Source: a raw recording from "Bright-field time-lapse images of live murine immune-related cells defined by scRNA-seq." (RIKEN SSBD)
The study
The depositors filmed single live mouse cells in bright field, then isolated each one with an automated cell picker and profiled it by single-cell RNA sequencing, which gave its type. One set covers three cell lines (T cell, leukemia, hematopoietic progenitor), apparently imaged as a mixture (inferred from the file name); another covers primary blood CD4+ T, CD8+ T and B cells.

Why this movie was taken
It is one recording of many, made to pair label-free images with a sequencing-defined cell type; it was not chosen for any event. It shows one cell assigned to the T cell line. No treatment, stimulus or control is recorded; medium, temperature and substrate are unknown. Nikon Ti2-E, 20x objective, one focal plane, greyscale transmitted light; brightness is optical contrast that depends on focus, not a reporter. 30 frames, 1 min apart, 0 to 29 min. The field is a 32 x 32 µm crop, apparently re-centred on the cell in each frame, so travel across the dish cannot be read. Frames were enlarged 4x (0.08 µm per pixel as shown; original 0.32 µm) with one fixed contrast; none were dropped or averaged.

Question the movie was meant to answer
What do the shape, outline and internal texture of this cell look like in bright field over 29 min, and do they change?

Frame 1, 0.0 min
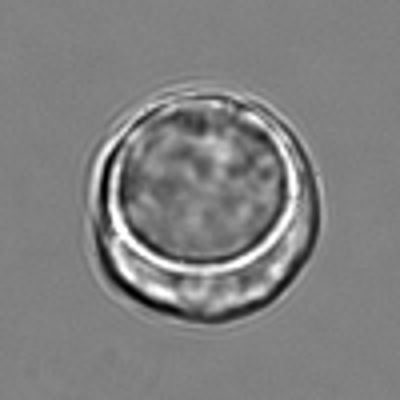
The system is a single cell from a mouse T cell line, a proliferating lymphoid cell. In such cells a large nucleus normally fills most of the volume, leaving a thin rim of cytoplasm with mitochondria and vesicles. An actin-myosin cortex under the plasma membrane sets the outline: low, even tension keeps an unattached cell round, whereas local actin growth or contraction produces ruffles, a trailing uropod or blebs. The recording asks how stable this architecture is over half an hour without labels, before the cell is picked for sequencing.

At the start the cell is rounded, about 18 µm across, with no lamellipodium or uropod, so it is not visibly polarised for crawling. Its interior is strikingly divided: a nearly circular compartment about 13 to 14 µm wide sits off-centre, pushing the granular cytoplasm into a crescent on one side. A large nucleus would be the ordinary guess, but its edge should be faint: in HeLa cells nucleoplasm is only slightly less refractive than cytoplasm (PMC8816383). Here the compartment's boundary is at least as strong as the cell's own outline and reverses its bright and dark sides, as expected of something optically much lighter than cytoplasm. Three other cells of this line filmed the same way show no such compartment. A giant fluid-filled vacuole is therefore the leading reading, with the mottling seen through it probably lying in cytoplasm above or below, and the nucleus probably displaced. A bleb overlying the cell body, or an engulfed cell, remains possible, because one focal plane cannot show depth.

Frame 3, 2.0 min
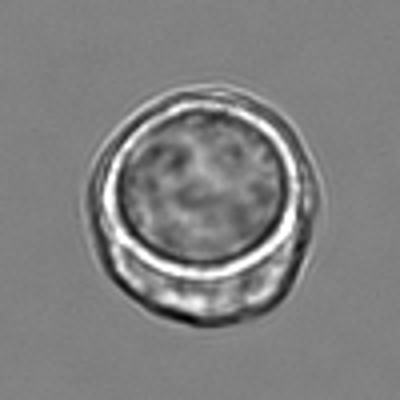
The cell keeps its two-part architecture while its contents and surface stay mobile. The large compartment remains about 13 to 14 µm wide, neither swelling nor collapsing, so nothing here suggests rapid osmotic filling. Its boundary, which merged with the cell edge opposite the crescent at the start, is now separated from it by a thin rim of cytoplasm almost all the way round. That fits an internal compartment better than a bleb at the side, though a small tilt or focus change could do the same.

The mottling inside is rearranged at each minute, with few patches traceable. Chromatin usually shifts more slowly than this, so a plain nucleus is now somewhat less convincing, unless it is rotating or the focal plane is drifting. Granules in the crescent, probably mitochondria and vesicles, also reshuffle. Small shoulders at the flanks alter from minute to minute, probably reflecting local cortical activity, but no lasting protrusion or polarity forms.

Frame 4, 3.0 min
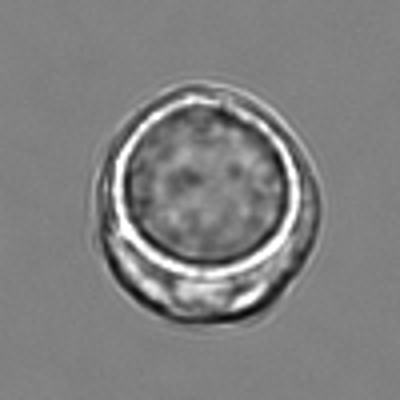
The cell keeps its plan but deforms slightly, as expected of a soft body under an active cortex. The large compartment narrows by roughly half a micrometre and lengthens by about half as much, becoming nearly circular. One flank of the cell draws in by about half a micrometre too, while the other carries a low shoulder beside the crescent. Shape thus changes without clear swelling; uneven actin-myosin tension could squeeze the contents this way, though a slight roll would look similar.

The mottling seen through the compartment is again rearranged. The previous minute's two separate dark spots are replaced by one double patch, in a different place and more tightly spaced, so they cannot be followed as nucleoli in a turning nucleus, and turning the pattern does not make it match. Organelles moving in cytoplasm above or below the compartment would fit, as would a focus change. The crescent's granular material now lies in three patches, probably organelles rearranging as the cytoplasm moves. No protrusion or uropod forms.

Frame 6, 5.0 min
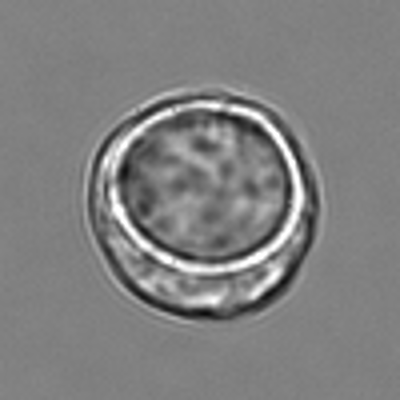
The cell rounds up while its large compartment flattens, suggesting that both yield to a shifting cortical load. At 4 min the cytoplasmic crescent is still angular, with fairly straight sides. By 5 min the earlier shoulder has smoothed out and the cell is about 1 µm shorter along the compartment-to-crescent axis and about half a micrometre wider across it. The compartment widens by roughly half a micrometre and shortens slightly, reversing the deformation described at 3 min, and one side becomes noticeably flatter. Uneven actin-myosin tension relaxing and re-forming could do this without a net volume change, though a roll of the cell could also contribute.

The flattening says that the compartment is soft, but not what it is: a slack vacuole squeezed between cortex and cytoplasm deforms as readily as a nucleus. The mottling cannot be followed from minute to minute. The crescent's organelles have rearranged again, and a shallow notch marks its outer edge, without polarisation or a growing bleb.

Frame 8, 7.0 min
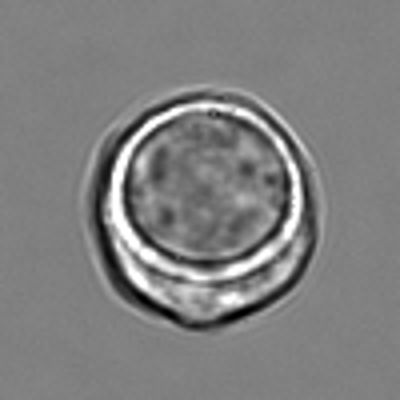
The cortex of this T cell reshapes the crescent from a rounded cap into a blunt point, while the large compartment becomes rounder again. At 6 min the outline is faceted, with a flattened outer edge to the crescent. By 7 min the sides beside that edge have straightened and converge on a small tip, and the cell is about 0.6 µm longer along the compartment-to-crescent axis. Contraction along the flanks could push cytoplasm there, or local actin growth could extend it. It may be an early uropod-like pole, but one frame cannot distinguish that from a passing bulge.

The compartment has narrowed by about half a micrometre since 5 min, undoing its brief flattening, as an elastic or tensed boundary would. Two dark spots lie close together near one side at 6 min. The nearest pair at 7 min is about twice as far apart, so these are not securely the same objects and give no evidence for nucleoli. The thicker bright boundary suggests some focal shift, which could also smooth the mottling.

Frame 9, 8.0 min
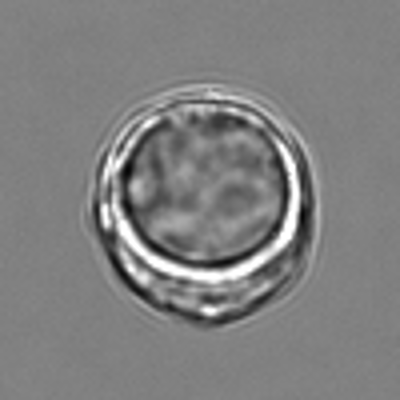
The T cell keeps its pole at the crescent, but the tip softens instead of growing. The flanks beside it still converge, yet the small nub of 7 min is now a blunter point, and the cell has shortened by up to about 0.8 µm along that axis. A second minute makes a purely momentary bulge less likely, while the shortening gives little support to a developing uropod. The cortex there has probably relaxed slightly.

The large compartment stays between 13 and 14 µm wide, so it is not filling or collapsing. Opposite the crescent its bright boundary breaks up and nearly merges with the cell edge, as at the start; it may press against the cortex there, or the cell may have tilted. Bright patches appear in the thin rim along one flank, perhaps organelles or a small membrane fold.

The dark spots of the previous minute are replaced by broader mottling. Material moving over or under the compartment, cell rotation or a focus shift could all do this.

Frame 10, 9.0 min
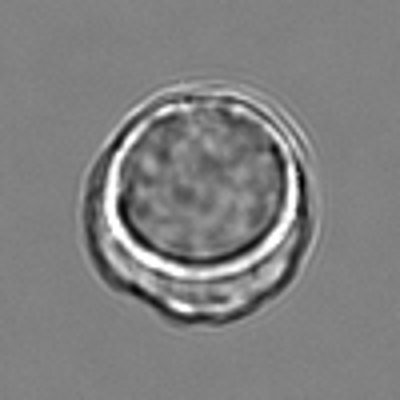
The T cell's cortex breaks up the single pole at the crescent into a scalloped edge, so the uropod-like reading of 7 to 8 min now looks unlikely. Two low shoulders flank a broad central lobe, with shallow indentations between them and a slight notch at the old tip. Local bands of actin-myosin contraction could pinch the edge while cytoplasm bulges between them; shallow ruffles or early blebs are also possible. The lobes do not look like clear, organelle-free blebs, and one frame cannot show whether they are growing.

The cell is only about 0.3 to 0.5 µm wider and hardly longer, probably because a little cytoplasm has shifted into the flanks, although a roll could contribute. The bright patches in one flank's rim have gone, favouring a passing fold or focus effect over a stable organelle cluster. The large compartment hardly changes width. Its mottling is finer and again untraceable.

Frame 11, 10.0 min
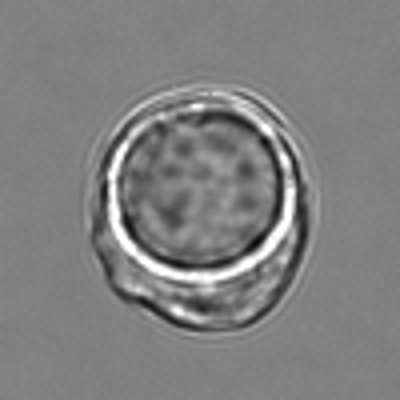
The T cell's cortex resolves the scalloped edge into one broad, rounded lobe. The crescent's indentation on one side has filled out into a smooth curve, while the opposite indentation persists beside a small angular shoulder. The cell is about half a micrometre narrower and up to 1 µm longer, and the crescent is roughly a third of a micrometre deeper, so cytoplasm has probably been squeezed from the flanks into this pole by cortical tension; a roll could mimic this. The lobe contains granular material, with a new dark patch near its middle, which argues against a clear, organelle-free bleb. An elongated pole has returned, so I dismissed polarity too firmly at 9 min, but it is broad and not uropod-like.

The large compartment narrows by about a third of a micrometre, within its usual range, and its boundary opposite the crescent is more complete. Its mottling now forms coarser, discrete dark patches. None can be matched securely to the previous minute, so organelles passing over or under the compartment, focus or rotation may explain them.

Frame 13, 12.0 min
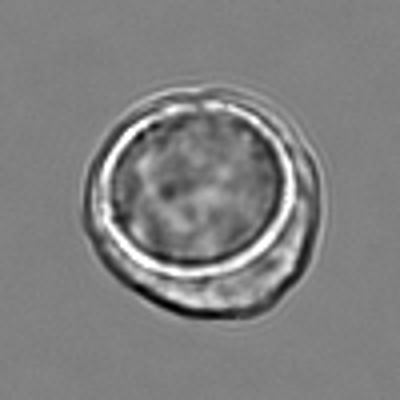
The T cell first draws its pole out further, then lets the body spread sideways and loses it. By 11 min the crescent's remaining indentation and shoulder have filled into an even curve, leaving a slight notch at the opposite corner, and the cell is at its slimmest so far, about 19 µm long and 16 µm wide. Over the next minute it widens by about 2 µm and shortens by roughly 1 µm or a little more, so that long axis disappears. Cytoplasm now gathers toward one flank, swinging the thickest part of the crescent round by 10 to 15 degrees and leaving it lopsided. Cortical tension has probably been redistributed, though a roll could contribute.

The large compartment widens with the cell, by roughly 0.7 µm, becoming slightly oval as it did at 5 min. Two such episodes suggest that it is mechanically coupled to the cell body and deforms with it, as a slack vacuole or a soft nucleus would; the coupling does not separate them. A compact dark spot has no clear predecessor. The crescent's dark patch has dispersed, and its thicker dark edge suggests a focal shift, so organelle movement is uncertain.

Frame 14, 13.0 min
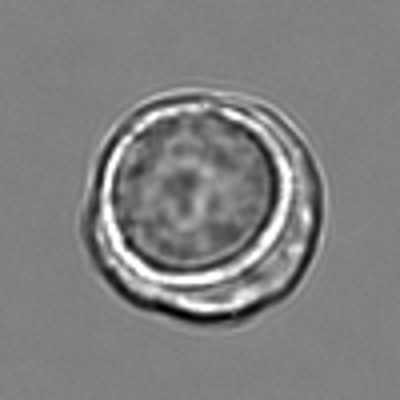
The T cell's cortex scallops the crescent again and gathers more cytoplasm into one flank, while the large compartment springs back toward a circle. The smooth edge of 12 min now carries a low central lobe between two shallow indentations. The neighbouring flank's rim thickens to about 3 µm, and the thickest part of the crescent swings round by roughly another 10 degrees, so the lopsidedness is growing. The scalloping resembles that at 9 min, so the cortex probably alternates between even tension and local bands of actin-myosin contraction. The lobe sits over granular cytoplasm and is not a clear bleb, though shallow ruffling could look similar.

The compartment lengthens by about half a micrometre toward the crescent and narrows by a similar amount, thinning the cytoplasm there. The cell stays almost as wide as before, so the two do not always deform together. Rounding of a tensed vacuole or elastic recoil of a nucleus would both fit, as would a slight roll.

The compact dark spot is replaced by broader central patches, so it cannot be identified as a nucleolus.

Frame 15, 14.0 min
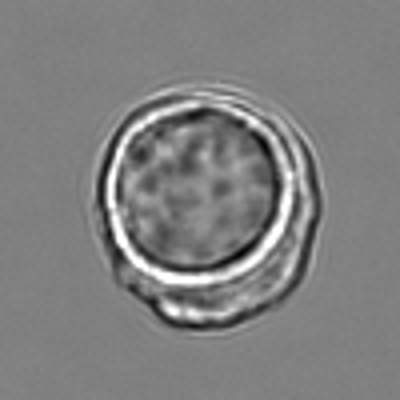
The T cell's cortex draws in one flank and turns the low central lobe into a broader, deeper pole, much as scalloping gave way to a single lobe between 9 and 10 min. The cell is about 1 µm narrower and nearly 1 µm longer, and the crescent is deeper at its outer edge while the rim along the drawn-in flank thins. Actin-myosin contraction has probably squeezed cytoplasm toward the pole, though a roll could mimic this. The return of this sequence favours a cortex that repeatedly redistributes tension over a developing uropod.

Between that flank and the lobe, the cell edge now forms a small, faint, angular shoulder beside a sharper indentation. It may be a thin membrane fold or ruffle; a small bleb is possible.

The large compartment narrows and lengthens only slightly, so it neither fills nor collapses. Its central patches give way to several discrete dark spots, as at 10 min, but these lack secure predecessors, so they do not settle whether it is a nucleus.

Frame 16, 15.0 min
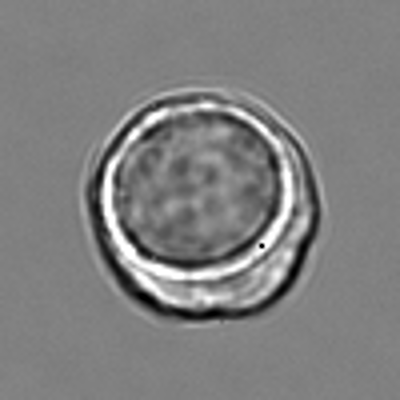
The T cell's cortex gives up the deep pole within a minute, returning the cell to a nearly round outline. The cell is about 1 µm shorter along the compartment-to-crescent axis and nearly 1 µm wider, as the drawn-in flank fills out and the crescent thins by roughly half a micrometre. Cortical tension on that flank has probably relaxed, letting cytoplasm flow back, though a roll could contribute.

The angular shoulder and its indentation disappear into a smooth edge. That suits a short-lived fold or ruffle, but blebs can also retract this fast, and the thicker dark edge suggests some focal shift. A shallow indentation now marks the opposite flank, so local contraction may have switched sides.

The large compartment flattens by about half a micrometre and widens slightly, again deforming with the cell. This restores some support for mechanical coupling, but both a soft nucleus and a slack vacuole could yield this way. Its dark spots are fainter and cannot be matched.

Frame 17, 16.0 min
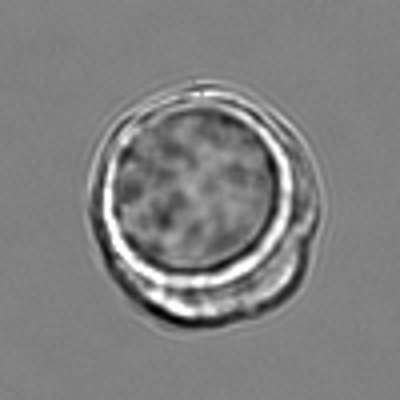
The T cell's cortex makes the outline uneven again, and the body lengthens by about 1 µm along the compartment-to-crescent axis while narrowing slightly. A shallow dip where one flank meets the crescent deepens into a sharp indentation under a small shoulder, probably a local band of actin-myosin contraction. Beside it, a second notch sets off a smooth, pale lobe, while granular and bright material gathers in the rest of the crescent. That clearer lobe is more bleb-like than the earlier granule-filled ones, but it does not clearly balloon outward, so cytoplasm pinched between contracting bands remains as likely.

The large compartment lengthens by about half a micrometre and becomes nearly circular, again following the cell's shape without clear filling. The rim opposite the crescent looks wider and its outer edge fainter, so part of the elongation may reflect tilt or focus. Dark patches seen through it are bolder and concentrate on one side. None has a secure predecessor, and organelles in cytoplasm over or under the compartment would explain them as well as chromatin.

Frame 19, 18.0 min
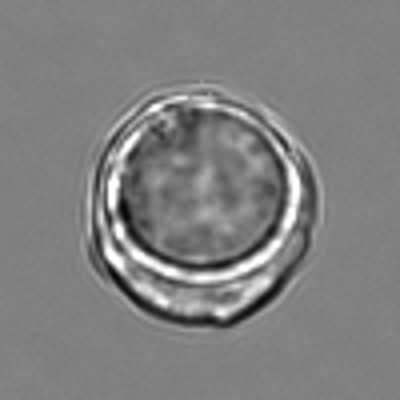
The T cell's cytoplasm flows out of its swollen flank and the large compartment re-centres, while the cortex evens out the notched crescent and then pulls it into a faceted edge. By 17 min both notches have filled and the pale lobe has merged into a smooth curve. It never ballooned, which favours cytoplasm pinched between contracting bands, though a bleb that retracted within the minute remains possible. By 18 min the flank that had been thick since 12 min thins from about 2.7 to 1.9 µm, and the compartment moves back toward it by about 0.6 µm. The crescent's thickest part swings back by about 25 degrees, ending a lopsided phase of some six minutes; a reverse roll could do the same. One side of the crescent has straightened between two corners, the sharper one a small nub at the outer edge. Renewed local tension probably explains this, but the nub is too new to call a pole.

The compartment's complete boundary at 17 min is interrupted by 18 min on the side away from the crescent, where fine granular material appears. These may be organelles in cytoplasm lying over or under it, exposed by a roll or focus shift; without shrinkage, rupture is unlikely. A bold dark spot at 17 min is not identifiable a minute later.

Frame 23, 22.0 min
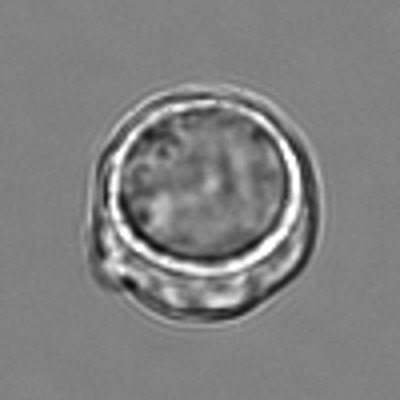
The T cell's cortex shifts its activity from the outer tip of the crescent to one flank, where a small bulge emerges. The nub of 18 min is gone by 19 min, so it was not a lasting pole. That flank straightens to a corner by 20 min, forms a shoulder above an indentation at 21 min, and by 22 min carries a smooth, pale bulge 1 to 2 µm wide beside a dark pinch. Local contraction probably forces out a small bleb, though a ruffle or fold is possible. A notch on the opposite side appears at 21 min and heals within a minute.

The fine granules over the large compartment stay in the same region, and some become small rings, probably vesicles or other organelles. Their persistence makes a brief focus effect less likely than I suggested, although whether they lie inside or over the compartment is unclear. Its boundary is complete again by 22 min with little size change, further arguing against rupture.

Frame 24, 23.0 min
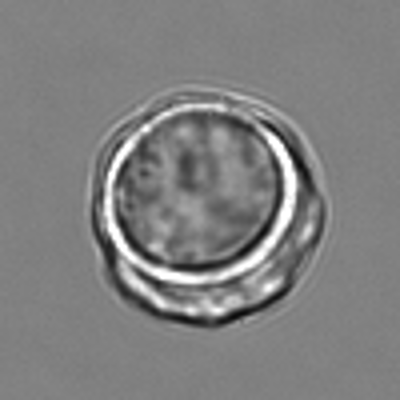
The T cell's cortex takes back the pale bulge within a minute, while cytoplasm gathers around the opposite flank. The first flank is now smooth apart from a shallow dip, and its dark pinch is gone. A small bleb retracting as cortex re-forms beneath it would fit; in other cells retraction takes about 1 to 2 min (PMC4632591). A collapsing fold would also fit. The crescent becomes lopsided, as it was from 12 to 17 min: the opposite flank swells into a low shoulder containing bright material, its rim thickening by about 1.2 µm to 3 µm, and the outer edge comes to a blunt tip. Cortical tension has probably moved cytoplasm there, although a roll could expose the same cytoplasm.

The large compartment shifts about 0.7 µm sideways within the cell, away from the swollen flank, so it is not rigidly fixed. Its distance from the crescent's outer edge hardly changes, and it lengthens only slightly, without clear filling. Fine dark granules remain along the same side but no longer form clear rings, supporting a lasting organelle-rich region while leaving individual vesicles unidentified. A new elongated central patch has no secure predecessor.

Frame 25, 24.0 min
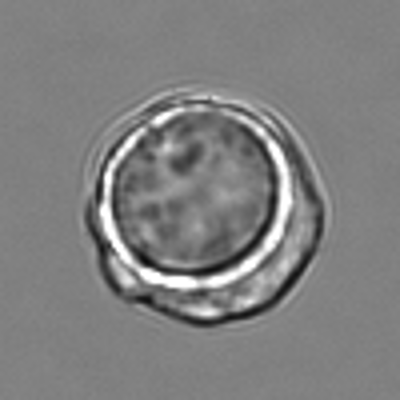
The T cell's cortex renews its activity on the first flank, while the opposite flank stays full of cytoplasm. Where the pale bulge retracted, a broad lobe now stands between the old dip and a new dark notch about 6 µm away, with a small shoulder beyond the dip. Recurrence there suggests that this stretch of cortex is weak or repeatedly contracting. The lobe contains bright material, so pinched cytoplasm fits as well as a bleb.

The opposite swelling persists but smooths into one broad curve, and its bright granules become less distinct; its rim thickens only slightly, to about 3.3 µm. The large compartment holds the displaced position it took a minute ago, moving by no more than about a tenth of a micrometre within the cell and without filling. The rim opposite the crescent thins.

The elongated dark patch probably persists, tilted by about 40 degrees and displaced by up to 1 µm. An organelle or group of organelles in cytoplasm over or under the compartment fits; a nucleolus or dense chromatin would fit only if the compartment were a nucleus. Nearby fine granules have given way to broader patches.

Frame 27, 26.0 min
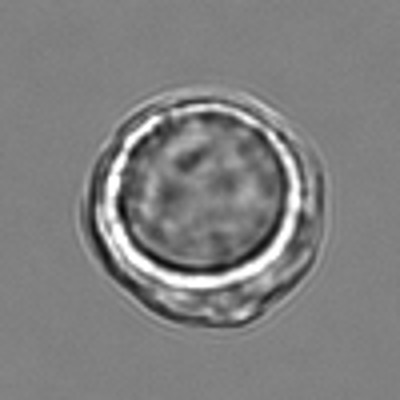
The T cell's cortex shifts its activity from the first flank to the opposite one. On the first flank the dip has filled by 25 min, so the lobe loses its outline, but the notch holds its place; by 26 min it too has nearly flattened, leaving a smooth, nearly straight edge. Meanwhile a sharp step cuts into the swollen flank at 25 min. A minute later the edge there looks doubled beside a deeper indentation, probably a membrane fold or ruffle over locally contracting cortex. The bright cytoplasm in that flank thins, from about 3.3 to 2.5 µm, and the large compartment moves back toward it by about 0.7 µm without obvious size change. Returning cytoplasm could re-centre it, as could a reverse roll.

The elongated dark patch persists at much the same place relative to the compartment, smaller but similarly tilted, and broadly follows its shift. It has now been followed for three minutes, unlike most of the mottling, and the whole pattern matches well only from 25 to 26 min. A lasting organelle lying over or under a vacuole would fit, as would a nucleolus if the compartment were a nucleus, so the patch does not decide between them. Its steady tilt gives no support to continued turning after 24 min.

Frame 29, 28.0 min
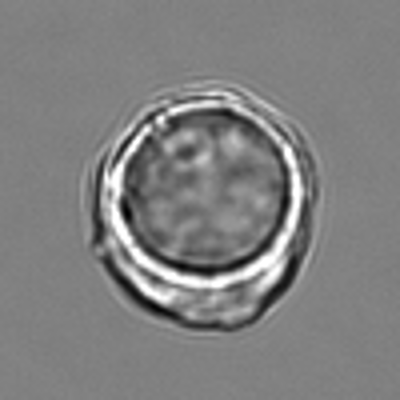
The T cell's cortex draws in the swollen flank, then reshapes the crescent into a blunt pole. By 27 min that flank's rim is about 0.6 µm thinner and its doubled edge and indentation have smoothed, which favours a short-lived fold or ruffle, and the crescent is no longer lopsided. By 28 min shallow concavities flank the crescent's tip, and the cell is roughly 0.7 to 1 µm longer than at 26 min. Contracting flanks have probably pushed cytoplasm there, though the broken compartment boundary opposite suggests some tilt or focal shift.

A tiny bead appears on the first flank at 27 min and stays in place at 28 min; it may be a small bleb, membrane tag or attached vesicle.

The large compartment hardly changes size. Its dark patch probably persists within about 1 µm, but becomes compact and bright-rimmed. Five minutes of continuity show a real, lasting structure; its changing form and bright rim suit an organelle over or under the compartment, or partial defocus, at least as well as a nucleolus.

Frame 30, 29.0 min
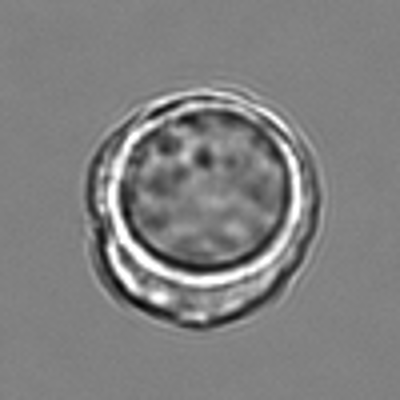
The T cell's cortex lets the blunt pole go within a minute, much as it did by 12 and 15 min. The concavities beside the tip largely fill, leaving a rounder cell, about 0.7 µm wider, with only a slight point at the crescent's edge. Flank tension has probably relaxed, letting cytoplasm return. The first flank now bulges gently above a shallow notch, and its bead is no longer distinct, so it may have been absorbed, detached or left focus. Bright granules stand out in the crescent.

The large compartment keeps its size, and its boundary closes again, which fits tilt or focus rather than rupture. Several dark spots replace the rimmed patch. Two lie about 1.5 µm to either side of its former place, so neither is a secure match.

Over 29 min the cell repeatedly remodels its outline without dividing, bursting or acquiring lasting polarity. The compartment neither fills nor collapses. Its boundary has stayed as strong as the cell's own outline and opposite to it in contrast throughout, so a giant fluid-filled vacuole remains the best reading; a nucleus is unlikely, but without DNA and membrane labels neither it nor an overlying or engulfed body can be excluded.

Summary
A rounded mouse T-line cell holds a stable internal plan while its outline keeps changing. The cell is about 18 µm across, and a compartment 13 to 14 µm wide pushes granular cytoplasm into a crescent up to about 4 µm thick on one side. The compartment's boundary is as strong as the cell's own outline and opposite to it in contrast in every frame, so it is most likely a giant fluid-filled vacuole, not a nucleus. The surface behaves like an actin-myosin cortex whose tension varies locally, though actin was not imaged and slight rolling could mimic some changes. A blunt pole forms at the crescent at 7 to 8 min and breaks into scallops at 9 min. Broad poles follow at 10 to 11, 14 and 28 min and are lost by 12, 15 and 29 min. Notches come and go at 16 to 18 min, and a pale bulge, probably a small bleb, emerges at 22 min and is gone by 23 min. Twice, at 12 to 17 and 23 to 26 min, cytoplasm gathers in the same flank, thickening it from about 2 to 3 µm, while the compartment shifts up to about 0.8 µm the other way; both times it re-centres. The compartment deforms slightly without filling, collapsing or visibly rupturing, and the cell neither divides nor develops a lasting uropod.

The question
The movie answers this partly. The outline clearly changes: it is rounded but slightly angular at 0 min, tapered at 8, slimmest at 11, drawn into a pole with a shoulder at 14, bulged at one flank at 22, and rounder again at 29. The two-part architecture is present throughout, so the changes are local and mostly reversible. Internal texture also varies, with fine granules and rings at 22 min and discrete dark spots at 14 and 29 min; most of it cannot be followed from minute to minute, apart from one dark patch at 23 to 28 min. One focal plane cannot separate true rearrangement from rolling or focus drift, nor exclude a body above or below the cell. Three other cells of this T cell line filmed the same way lack the compartment, so this cell may not be typical.

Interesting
1. A T cell carrying a probable giant vacuole still has a lively cortex. If both are roughly spherical, the compartment takes up about two fifths of the cell's volume. In detached epithelial cells a giant single vacuole forms when actin is disrupted (PMC11542918), and vacuoles from excess macropinocytosis can accompany cell death (PMC4329815); whether either route applies here is unknown. Confidence in a vacuole is moderate, because depth was not recorded. Confocal stacks with a DNA dye, a membrane dye and a fluid-uptake tracer would test it and find the nucleus.

2. The crescent stays on the same side throughout but swings by 20 to 35 degrees and back in two episodes. The cell may have a lasting internal axis with cytoplasm sloshing around a mobile vacuole, or it may rock as a whole. I am confident of the swings if crops were not rotated, but not of their cause. Faster stacks with an organelle label would separate flow from rocking.

3. The junction between crescent and one flank carries a shoulder at 14 min, a bulge at 22 min and a lobe at 24 min. That cortex may be weakly attached or repeatedly contracting; confidence is low to moderate, because a roll could bring different membrane there. Faster imaging of F-actin and membrane, with and without myosin inhibition, would help.

